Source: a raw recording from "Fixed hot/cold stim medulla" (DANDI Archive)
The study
The authors image calcium by two-photon microscopy in live larval zebrafish while the water flowing past is warmed and cooled, to ask how medulla neurons represent hot and cold.

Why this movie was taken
It is one of many; optical planes were recorded one after another, each during its own run of the same temperature sequence. This is fish 91, 6 days post fertilisation, nac -/-; Elavl3-H2B:GCaMP6s, plane index 9, aimed at the medulla; neighbouring regions may be included. The indicator is in neuronal nuclei: each small spot is a nucleus, brighter when its neuron is active. One grey panel, 0-1068 s, 171 frames, each a 6.3 s average; pixels 0.893 µm. Approximate stimulus: 24.7 °C to 31 s; 19.9 by 81 s; 24.2 by 109 s; 29.1 by 171 s; 32.1 by 231 s, held near 31.6 to 309 s; 19.9 by 418 s, 18.5 by 500 s; 24.0 by 550 s; 30.4 by 670 s, held to 740 s; 26.0 by 813 s; 19.3 by 930 s; 27.1 by 1016 s; 25.5 by 1054 s; 27.6 at the end. Averaging hides fast events; speckle is photon noise; motion and bleaching are uncorrected, focus may drift, and orientation may be rotated or mirrored. It may be uneventful.

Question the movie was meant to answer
Does nuclear calcium fluorescence in this plane change with water temperature, and if so where and when?

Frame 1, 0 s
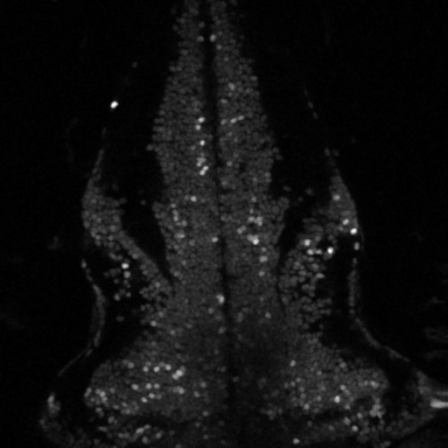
The hindbrain of a living zebrafish larva lies across this optical plane. Densely packed neurons form two halves of the medulla on either side of a dark midline, probably narrowing caudally toward the spinal cord and broadening rostrally, possibly into the cerebellum. Dark regions flanking the medial columns are probably mostly neuropil, whose axons and dendrites lack this nuclear indicator, and further neuron groups lie lateral to them.

In other work, trigeminal and somatosensory neurons detect skin temperature, partly through TRP channels, and pass the signal to hindbrain circuits that shape swimming. Firing admits calcium, which reaches the nucleus and brightens H2B:GCaMP6s; this sensor rises and decays over seconds, so it reports sustained activity better than single spikes. The coming cooling and warming will test whether neurons follow absolute temperature, its direction of change, or neither.

At about 24.7 °C, before the first cooling, most neurons show low, even fluorescence, while a sparse minority are bright: a paramedian chain in one half of the caudal medulla, a mid-medullary cluster in the other, scattered lateral cells and rows in the broad rostral region. These may be spontaneously active, but one frame cannot separate activity from strong expression. The left-right differences could also reflect a tilted plane.

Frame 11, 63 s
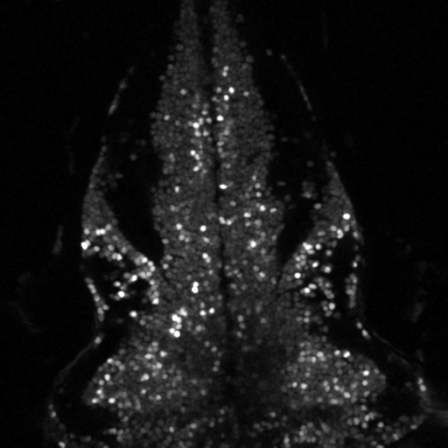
Cooling is accompanied by a growing wave of neuronal activity in both halves of the hindbrain. From 13 to 31 s, near 24.7 °C, few nuclei are bright, although the lateral groups are already rising by 31 s. These groups brighten further by 44 s, early in the cooling; by 63 s, near 21.7 °C, they are joined by scattered medullary neurons, paramedian caudal cells, a tight one-sided cluster in the rostral medulla and many neurons in the broad rostral region.

Many neighbours stay dim, so calcium entry into selected neurons explains this better than a uniform effect of temperature on the sensor. Cold-sensitive afferents probably recruit these circuits, but spontaneous or swim-related activity could contribute, and one ramp cannot separate cold from falling temperature.

Correction: tissue outlines shift between 0 and 13 s, so the early loss of the rostral rows probably reflects a change of depth rather than silencing; 13–31 s is the safer baseline.

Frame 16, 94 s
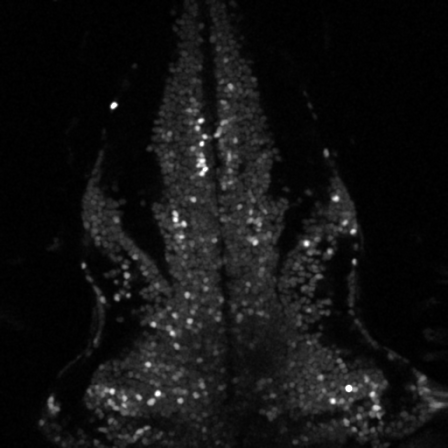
The cooling response crests near the coldest water, then collapses as the water rewarms. By 75 s, around 20.5 °C, more medullary neurons have joined, especially along both paramedian columns, while the lateral groups stay bright. Medullary activity peaks at 75–82 s, slightly after the lateral groups, and then most active nuclei in both halves fade by 94 s. Tissue outlines keep shifting from 75 to 94 s, so the plane is moving while the cells dim: the steep lateral loss in particular may be partly a change of depth. Falling activity and calcium clearance still probably explain much of the decline, because it spans both halves and several regions.

The water is near 21.8 °C at both 63 and 94 s, yet far fewer neurons are bright now. Slow sensor decay should leave the later nuclei brighter, so absolute temperature alone fits poorly. Falling-temperature drive or adaptation during cold are likelier, though the depth change weakens this comparison.

A one-sided paramedian chain, a small mid-medullary cluster and neurons at the rostral region's edge remain bright, perhaps through slower decay, persistent firing or strong expression.

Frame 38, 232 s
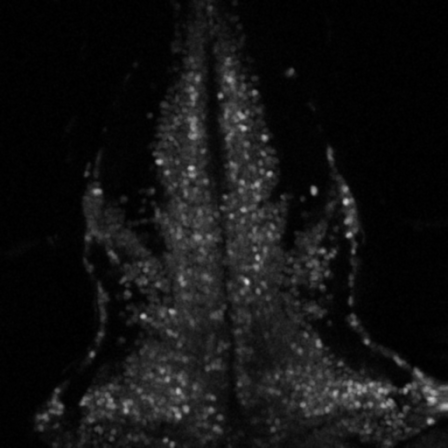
Warming first engages small, changing groups of neurons, and a probable movement at 157 s briefly excites many more. A one-sided row beside the rostral medullary midline is bright from 113 to 151 s, while the water holds near 24.2 °C and then begins to warm. Similarly placed cells were bright at 13–31 s near 24.7 °C, before any cooling, so the row is probably active in neutral water rather than driven by warming. It dims from 163 s and is silent by 188 s, near 29 °C; suppression by warmth would fit, though the plane shifts between 145 and 163 s.

At 157 s, near 27 °C, nuclei smear along the body axis and both halves of the medulla brighten for one frame, as a brief swim or struggle would produce. Neurons lateral to the row are then bright from 163 to 182 s and fade by 195 s, with outlines steady and the water held near 29 °C. Adaptation to warming or recovery after the movement could explain this.

As the water warms from about 30 to 32 °C, many medullary neurons in both halves brighten from 214 s, most strongly at 220 s, again with smearing. By 232 s the medulla is already fading and tissue outlines have changed greatly, so movement, with some cells newly in focus, fits better than a steady heat response.

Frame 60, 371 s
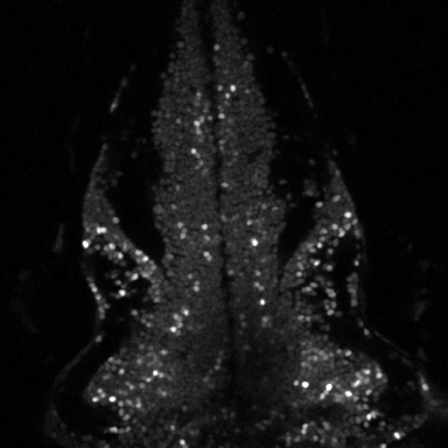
Cooling again recruits the lateral hindbrain groups, now while the water is still warm. During the steady hold near 31.6 °C, only scattered neurons are bright at 276 and 302 s, with slight, single-frame medullary brightening at 295 and 308 s, so this plane shows no widespread, sustained heat response. The broad pattern at 232 s is gone by 258 s with heat unchanged, but the plane also shifted, so adaptation cannot be claimed.

The plane still drifts from 302 to 327 s and is steadier from 333 to 371 s. Within that steadier window lateral groups on both sides and neurons in the rostral region, already rising near 29 °C, intensify through 346 and 371 s, joined by a few mid-medullary cells. At 371 s the water is near 25 °C, close to the quiet 13–31 s baseline. This strengthens the case for falling-temperature drive over a cold threshold, probably through relayed cooling-sensitive afferents, although a threshold reset by prior heat, or swimming, could contribute. Most medullary neurons stay dim, arguing against a uniform sensor effect. Some of the brightest rostral cells differ between 346 and 371 s, suggesting staggered recruitment or slight drift.

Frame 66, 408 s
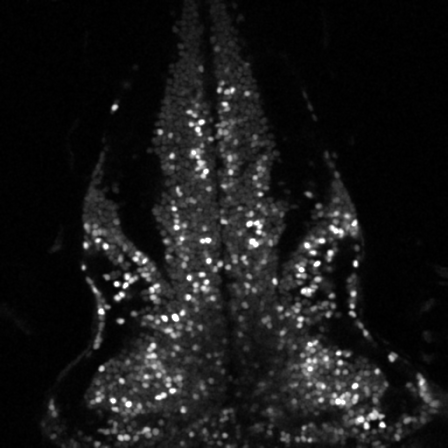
The second cooling wave now spreads from the lateral groups into the medulla. Between 371 and 383 s, only modest numbers of medullary neurons are added. The plane shifts depth by 390 s, so new cells at that step may have entered focus, but outlines are then steady to 408 s (about 23 to 21 °C). In that window, nuclei brighten progressively along both paramedian columns, in mid-medullary clusters and across the rostral region, while the lateral groups stay strongly active.

This repeats the first cooling's order, lateral before broad medullary. The two ramps have similar slopes, yet strong medullary recruitment comes later after onset here, at a similar temperature of roughly 20–22 °C. Medullary neurons may therefore need cold as well as falling temperature, whereas lateral neurons follow cooling from warmer water. Slow calcium accumulation, swimming or the depth change could also contribute. Many neighbours remain dim, so recruitment is still selective.

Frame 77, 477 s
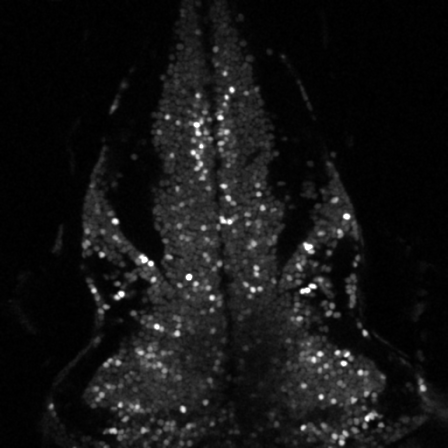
The cooling response peaks and then eases while the water is still cold. From 408 to 427 s medullary recruitment holds nearly level and the lateral groups already dim slightly, as fast cooling ends near 418 s. Recruitment then steps up in both halves and is broadest at 440 s, near 19.5 °C. Tissue outlines shift slightly at 434 s, so a small movement or depth change may add to that step. Fewer nuclei are strongly bright by 452 s, and lateral, medullary and rostral activity declines until about 465 s, then nearly levels off through 477 s, still above its state before cooling.

The water is still falling slightly, toward 18.9 °C, but the cooling rate dropped about sixfold near 418 s. Cold alone therefore does not sustain the peak, and its decline does not require rewarming. Weaker rate-driven input or adaptation fits the loss, while the level that remains could be a smaller, sustained cold response.

Paramedian chains in the caudal medulla, a few lateral cells and isolated mid-medullary neurons remain bright, perhaps holding that cold signal, or simply through strong expression.

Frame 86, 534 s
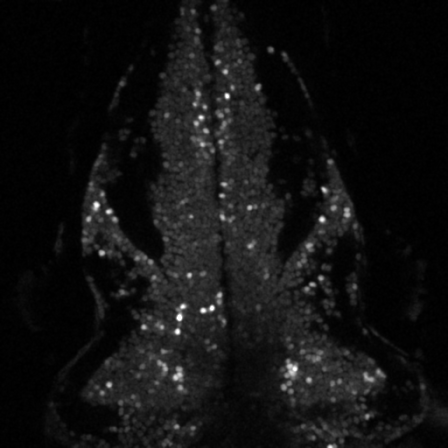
Rewarming silences much of the remaining cold-active population while a different, smaller set of neurons switches on. Through 503 s, near 18.5 °C, many mid-medullary, lateral and paramedian neurons stay bright, and rostral neurons in one half transiently brighten. Outlines remain fairly steady to 528 s, by which time mid-medullary cells and a bright lateral pair have dimmed as the water reaches about 21.6 °C. Their loss with rewarming, after holding through the cold, supports a sustained cold signal over strong expression alone. The caudal paramedian chains fade over the same period but remain visible.

Meanwhile, clusters at the medial edge of the rostral region brighten in both halves from about 496 s and peak near 515 s. Because they begin at the temperature minimum, warming cannot have started them; late cold drive, spontaneous or swim-related activity are likelier. A one-sided rostral medullary chain strengthens from about 496 s. A row nearer the midline joins by 521–534 s, where similar cells were bright at 24.7 °C before any cooling, so this may be a return to the neutral state, or of the plane to that depth, rather than a warming response. A slight depth shift by 534 s makes the last changes less certain.

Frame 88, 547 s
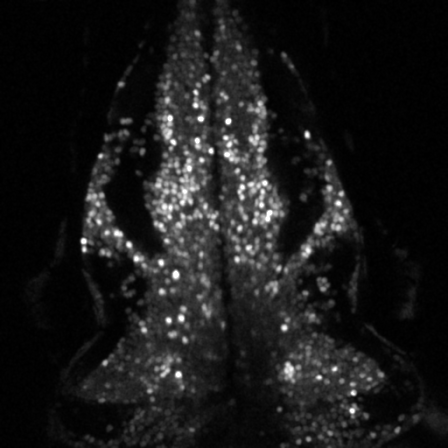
A sudden, widespread burst of activity sweeps the medulla on both sides, probably accompanying a vigorous swim or struggle rather than tracking temperature. At 534 s most medullary nuclei are evenly dim. By 540 s tissue is smeared along the body axis, as if the fish moved, and many neurons are already brighter. At 547 s focus is sharp again, with dense bright populations in the mid-medulla, along the lateral margins of both caudal columns and in the lateral groups.

The water warms steadily from about 22 to 24 °C, so a smooth thermal readout would not predict such an abrupt onset. Warming could have triggered the movement; motor commands and sensory feedback from it could then drive these neurons. Outlines changed, so some cells are newly in focus, and the one-sided rostral chain is no longer recognisable.

This makes movement a stronger explanation for the similarly broad, blurred pattern at 232 s, and shows that widespread medullary recruitment does not require cooling.

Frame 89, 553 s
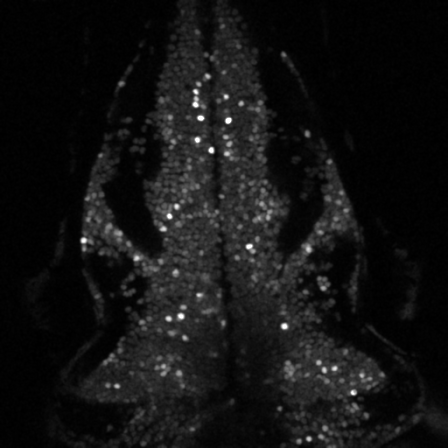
The widespread burst ends almost as abruptly as it began, which fits a brief swim or struggle followed by recovery better than a temperature response. Between 547 and 553 s, dense mid-medullary populations, neurons along the lateral margins of both caudal columns and the lateral groups all dim, while the water warms only about 0.4 °C. Outlines and many bright nuclei stay broadly in place, so most of this loss is probably calcium clearance after firing stopped. A drop this large in one frame is fast for a nuclear sensor, and the tissue is sharper now, so a small focus change may exaggerate it.

Some caudal paramedian neurons in both halves stay bright, as do a few mid-medullary and rostral cells. Their spaced arrangement matches the paramedian nuclei seen at 119–132 s near 24 °C, and differs from the denser chain that lit up during cold. They are therefore probably other cells at this depth, perhaps firing tonically or expressing strongly, and say nothing about whether the cold chain persists. A few new bright cells in the rostral region could be starting a warming response, but one frame cannot establish that.

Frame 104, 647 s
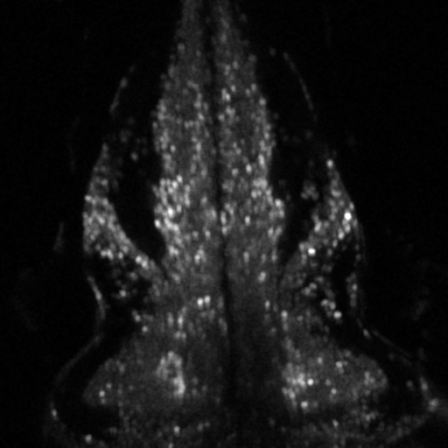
The medulla quietens while the water drifts only from about 24 to 25 °C, then erupts again as faster warming begins, probably around a swim or struggle. From 553 to 603 s most burst-recruited neurons fade. The caudal paramedian cells also dim, which fits slow decay after the burst, although depth drift could contribute.

From 572 s a one-sided row beside the midline in the rostral medulla is bright again, with a bright pair lateral to it, and persists through 635 s. Tissue outlines shift at the step where it appears, and similarly placed cells were bright at 13–31 s near 24.7 °C before any thermal change. The row is therefore better read as active in neutral water, and back in focus, than as warming-related. Scattered mid-medullary neurons rise modestly from 603 to 628 s.

At 641 s the tissue blurs along the body axis and the medulla begins to brighten. By 647 s, near 27 °C, neurons in both caudal columns, the mid-medulla, the lateral groups and medial rostral clusters are bright, still smeared. This resembles 540–547 s, so motor-related recruitment fits better than a graded heat response. Warming may have triggered the movement, and blur and depth change complicate its size.

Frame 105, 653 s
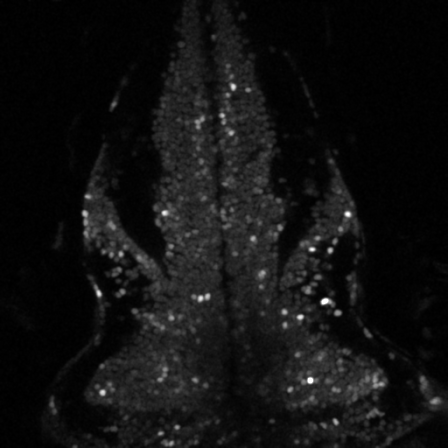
The second eruption is over within one frame while the water keeps warming, from about 27.3 to 28.1 °C, so a graded heat signal cannot explain it; a brief swim or struggle still fits better. The dense mid-medullary populations, the margins of both caudal columns, the lateral groups and the medial rostral clusters have nearly all fallen to an even, low fluorescence. Such a complete loss in about 6 s is probably too fast for calcium clearance and sensor decay alone. Nuclei are now sharply resolved and tissue outlines have moved, so a change from the movement-displaced depth probably contributes, and the 647 s frame may overstate how many neurons fired.

A sparse set stays active: a short one-sided row in the rostral medulla, a mid-medullary cell in the other half, and a few lateral and rostral neurons. The row was also bright at 647 s but lies in a different position and arrangement from the one at 635 s, so it may be other cells and cannot show that the earlier row persists through warming. Some caudal paramedian and lateral cells now stand out brightly, but refocusing could reveal them without new firing.

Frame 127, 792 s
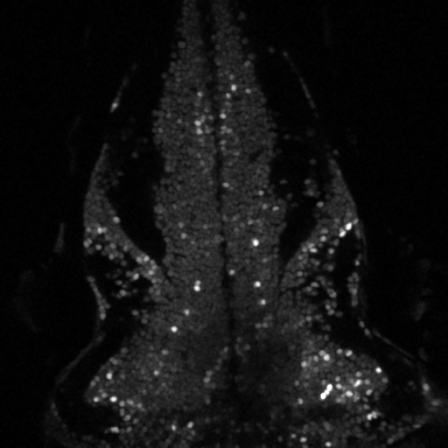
Cooling from the hot hold again recruits lateral hindbrain and rostral neurons, well before the water becomes cold. From 748 to 792 s outlines are fairly steady while the water cools from about 30 to 27 °C; lateral groups brighten modestly on both sides, and rostral neurons brighten in both halves but far more strongly in one. Only scattered medullary cells join. This third repeat strengthens falling-temperature drive for the lateral groups, probably relayed from cooling-sensitive afferents, and fits a later, colder requirement for broad medullary recruitment. The rostral asymmetry may reflect plane tilt.

Earlier, near 30.5 °C, many medullary and rostral neurons brighten in two brief episodes, at 672–679 and 697–704 s, each with nuclei slightly smeared. Activity is lower between them at 685–691 s, and by 710–716 s the medulla is dim with heat unchanged and a similar depth. Repeated movement therefore explains these episodes better than sustained heat drive. The first coincides with a large change of depth, to a plane like that at 232–251 s, so newly focused cells probably contribute to it.

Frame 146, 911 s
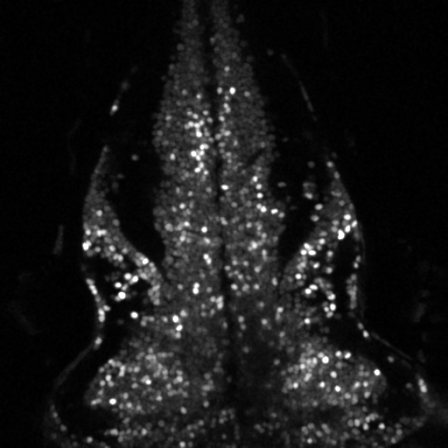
Cold now recruits the medulla broadly for a third time. Lateral and rostral neurons first dim from about 804 to 842 s, as cooling slows more than twofold near 26 °C; this fits rate-dependent drive, although gradual depth drift could contribute. When fast cooling resumes near 871 s they recover: from 873 to 892 s, around 24.3 to 22.6 °C, lateral groups on both sides and rostral neurons brighten while the medulla adds modestly. By 911 s, near 21 °C, dense active populations fill the mid-medulla, caudal paramedian chains and rostral region in both halves, though many neighbours stay dim.

This fast phase is about as steep as the earlier coolings and broad recruitment comes about 40 s into it, much as in the first cooling. In the second, which began in far warmer water, it took about 90 s; all three became broad near 20–22 °C. That supports a cold requirement for medullary neurons over a fixed delay, probably with falling temperature still contributing, since fast cooling from 31 to 26 °C recruited few of them. The final step is steep and outlines shift slightly at 911 s, so a swim or slight refocusing may enlarge it.

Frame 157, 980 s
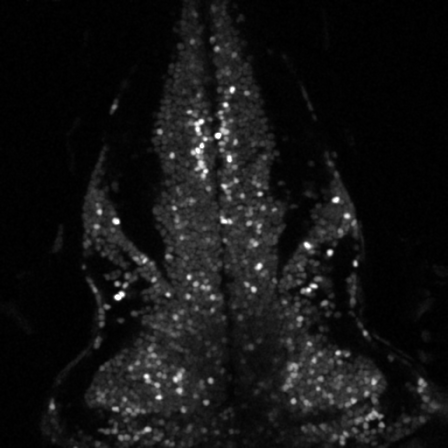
The third cold response peaks, then eases while the water is still cold, as the second did. Activity is greatest at 917–924 s, near 20 °C, and many medullary, lateral and rostral neurons in both halves dim by 942 s although the water is still cooling to about 19 °C. They then hold nearly level through 968 s in the cold plateau near 18.9 °C, and dim again from about 974 s as rewarming is about to begin. Outlines stay steady from 917 to 974 s, so these are probably real changes in activity: loss of falling-temperature drive or adaptation first, then loss of a sustained cold response.

The caudal paramedian chains are among the brightest cells throughout the plateau and still at 980 s, when the water has only just begun to warm, near 19.3 °C. Persistent firing in cold fits, as in the second cold period. A few lateral and midline cells persist too.

Small clusters at the medial edge of the rostral region stand out by 961–968 s, resembling those at 515 s. They rise before the water warms, so late cold drive or spontaneous activity is likelier than warming.

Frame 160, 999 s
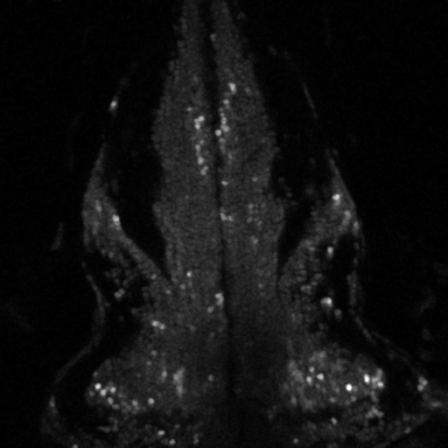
Rapid rewarming now silences most of the cold-recruited population. From 980 to 993 s, as the water passes from about 19.3 to 21.8 °C, most remaining medullary and lateral neurons fade into the even background; by 999 s, near 23 °C, few are left. The caudal paramedian chains keep their arrangement but dim too, staying the clearest survivors, which fits a persistent cold-related drive winding down as cold is removed. Outlines drift slightly at every step, so depth change may contribute.

Over the same steps, a few one-sided cells beside the rostral medullary midline stand out more clearly by 993 s. They lie where neurons were bright in neutral water before the first cooling, and the plane is moving toward that depth, so return to focus or to a neutral state explains them better than a warming response. In the rostral region, neurons toward the lateral edges are bright in both halves while many others fade.

At 999 s nuclei are smeared along the body axis, probably because the fish moved. That blur exaggerates the last dimming, and no widespread burst like that at 547 s is visible yet.

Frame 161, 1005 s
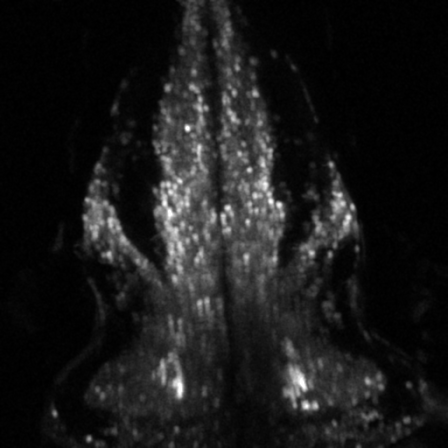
A sudden, bilateral burst of activity sweeps the medulla, most likely around a swim or struggle. At 999 s the columns were evenly dim apart from the caudal paramedian chains and a few scattered cells. By 1005 s, neurons along the lateral margins of both columns, the mid-medulla and the lateral groups are bright, and the medial rostral clusters are intense. The water is in its steepest warming, about 0.23 °C per second, reaching roughly 24.7 °C, but that ramp was already under way for two or three quiet frames, so a graded thermal readout would not predict this jump.

The same populations lit up at 540–547 and 647 s, near 23 and 27 °C. That argues against one temperature threshold, though all three bursts fall during warming, which may promote movement.

Nuclei are strongly smeared along the body axis, more than at 999 s, so movement seems to have begun just before the broad brightening. Previously bright lateral rostral cells and the one-sided row beside the midline are lost or unrecognisable, so a depth change contributes.

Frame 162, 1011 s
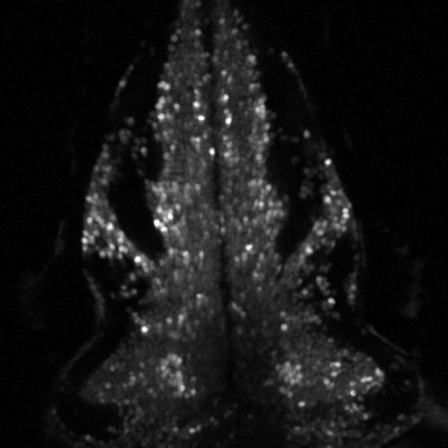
The burst is already subsiding in the medulla, as a brief swim or struggle would predict, while the water keeps warming from about 24.7 to 26.1 °C. The dense mid-medullary populations and much of the activity along both column margins dim between 1005 and 1011 s. Activity outlasts this in the lateral groups, in a tight one-sided cluster at the mid-medullary margin, and in a few caudal paramedian neurons of both halves, perhaps through continued firing or slow calcium clearance.

The medial rostral clusters remain active in both halves, though less intensely, and now resolve into many separate round nuclei. Lateral rostral neurons are bright again, mostly in one half. Their return supports depth change, rather than silencing, as the reason they disappeared at 1005 s.

The neuropil borders have shifted again, so individual medullary cells cannot be matched across this step, and refocusing probably exaggerates the decline.

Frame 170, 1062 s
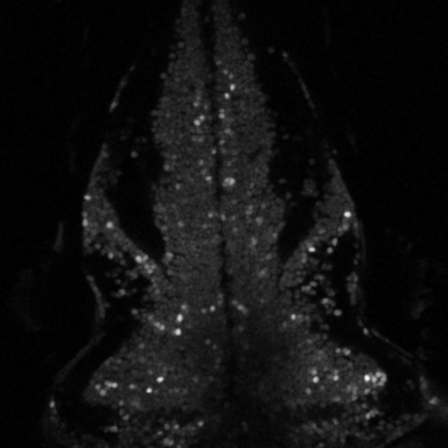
The burst ends and the medulla settles into sparse, local activity. Between 1011 and 1018 s the lateral column margins, mid-medulla and medial rostral clusters drop to low fluorescence. Nuclei also become sharper, so refocusing again exaggerates the speed of this loss. Outlines then stay fairly steady from 1024 to 1049 s, and the lateral groups fade more gradually, probably by calcium clearance.

During a brief cooling from about 27 to 25.5 °C, a pair of neurons beside the mid-medullary midline and a nearby single cell brighten by 1030–1037 s and fade by 1055 s. A small one-sided rostral medullary group strengthens by 1043 s, and scattered neurons in the rostral region rise slightly in both halves to 1049 s. Cooling onset or spontaneous firing could drive these cells. The lateral groups show no clear new wave, so a fall this small probably provides too little drive.

A spaced set of caudal paramedian neurons stays bright to 1049 s. Their arrangement matches cells bright at 119–132 and 553 s near 24 °C, not the denser cold-recruited chain, so they are probably different, tonically active or strongly expressing cells at this depth. Depth shifts at 1056 and 1062 s make their later dimming uncertain.

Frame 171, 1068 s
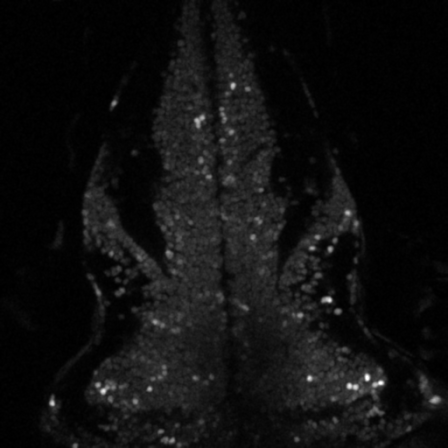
The medulla ends the recording in sparse, local activity, with no new wave or burst as the water rewarms from about 26.7 to 27.6 °C. Most medullary neurons stay evenly dim. Between 1062 and 1068 s the bright neurons at one side of the rostral medulla and in the lateral group on that side dim, while an adjacent pair in the opposite lateral group brightens. The neuropil borders also change, so a depth shift may account for this exchange, and it cannot be called a warming response.

A few caudal paramedian neurons are modestly bright in both halves, some more clearly than at 1062 s, probably because they have come into focus. The dense cold-recruited chain is not re-established, and these few cells may fire tonically or express the indicator strongly.

Across the movie, the best-supported temperature response remains selective recruitment during cooling: lateral groups first, then broad medullary activity near 20–22 °C. Warming-related clusters are fewer and less certain, and the abrupt bursts probably reflect movement.

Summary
Neurons of the zebrafish medulla and neighbouring hindbrain probably receive skin-temperature signals relayed from trigeminal and somatosensory afferents. Their firing admits calcium, which brightens the nuclear sensor over seconds. Near 24.7 °C, few neurons were active (13–31 s).

Each cooling recruited a selected population in both halves. Lateral groups rose early (by 44, 333 and 748–792 s), and broad medullary activity followed near 20–22 °C (63–82, 396–440 and 905–924 s). Lateral activity dipped at 804–842 s when cooling slowed. The second and third waves partly faded while the water was still cold, levelled off, then ended on rewarming; the first faded with rewarming.

No clear warming response appeared. A one-sided row beside the rostral medullary midline was bright in neutral water, including before any thermal change (13–31, 113–151 and 572–635 s), and silent by 188 s near 29 °C. Clusters at the medial edge of the rostral region rose late in cold, before rewarming (496–515 and 961–968 s).

Abrupt bilateral bursts at 540–547, 641–647 and 1005–1011 s, and weaker ones at 157 and 214–226 s, came with smeared nuclei and probably accompanied swims or struggles. The recording ended with sparse activity.

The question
Partly. Nuclear fluorescence changes with cooling, repeatedly and in both halves: lateral and rostral neurons often respond while the water is still warm, and the medulla broadly near 20–22 °C. The 333–371, 390–408 and 892–924 s frames show this best; 408 s against 13–31 s gives the contrast. Two neighbouring planes of this fish show the same three cold waves. Falling temperature and cold probably both contribute: peaks fade when cooling slows, yet part of the response holds through the cold plateaus until rewarming.

Sustained heat gave no sustained response: activity was sparse at 276–302 s, and the brightening near 30.5 °C came as two brief, slightly smeared episodes (672–679 and 697–704 s). The plane's depth shifted widely, most in the hottest water, and swimming was not recorded, so cells often cannot be matched.

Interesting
1. Burst and cooling populations differ. At 547, 647 and 1005 s the lateral margins of both columns are brighter than the caudal paramedian strips; at 408 and 917 s the order reverses. Separate motor and thermosensory populations are possible. Confidence is moderate for the pattern, because one neighbouring plane agrees but another does not, and low for cell identity. Tail recording with volumetric imaging, and a paralysed fish with fictive-swim recording, would test this.

2. Caudal paramedian chains stay bright through the cold plateaus (465–503 and 942–968 s), then dim on rewarming but outlast most neighbours to 999 s. They could hold a cold signal. The paramedian cells bright at 553 and 1018–1049 s are arranged differently and are probably other neurons at another depth. Confidence is high for the timing and moderate for its meaning. Long cold holds, constant-temperature controls and electrophysiology would test it.

3. The five clearest bursts all occur during fast warming, from about 23 to 31 °C. In the same fish, neighbouring planes recorded in other runs burst at similar stimulus times (157–163, 214–220, 540 and about 1000 s). Warming itself, rather than a heat threshold, may promote movement. Confidence is moderate. Randomised warming, cooling and constant trials with behaviour recorded would test it.

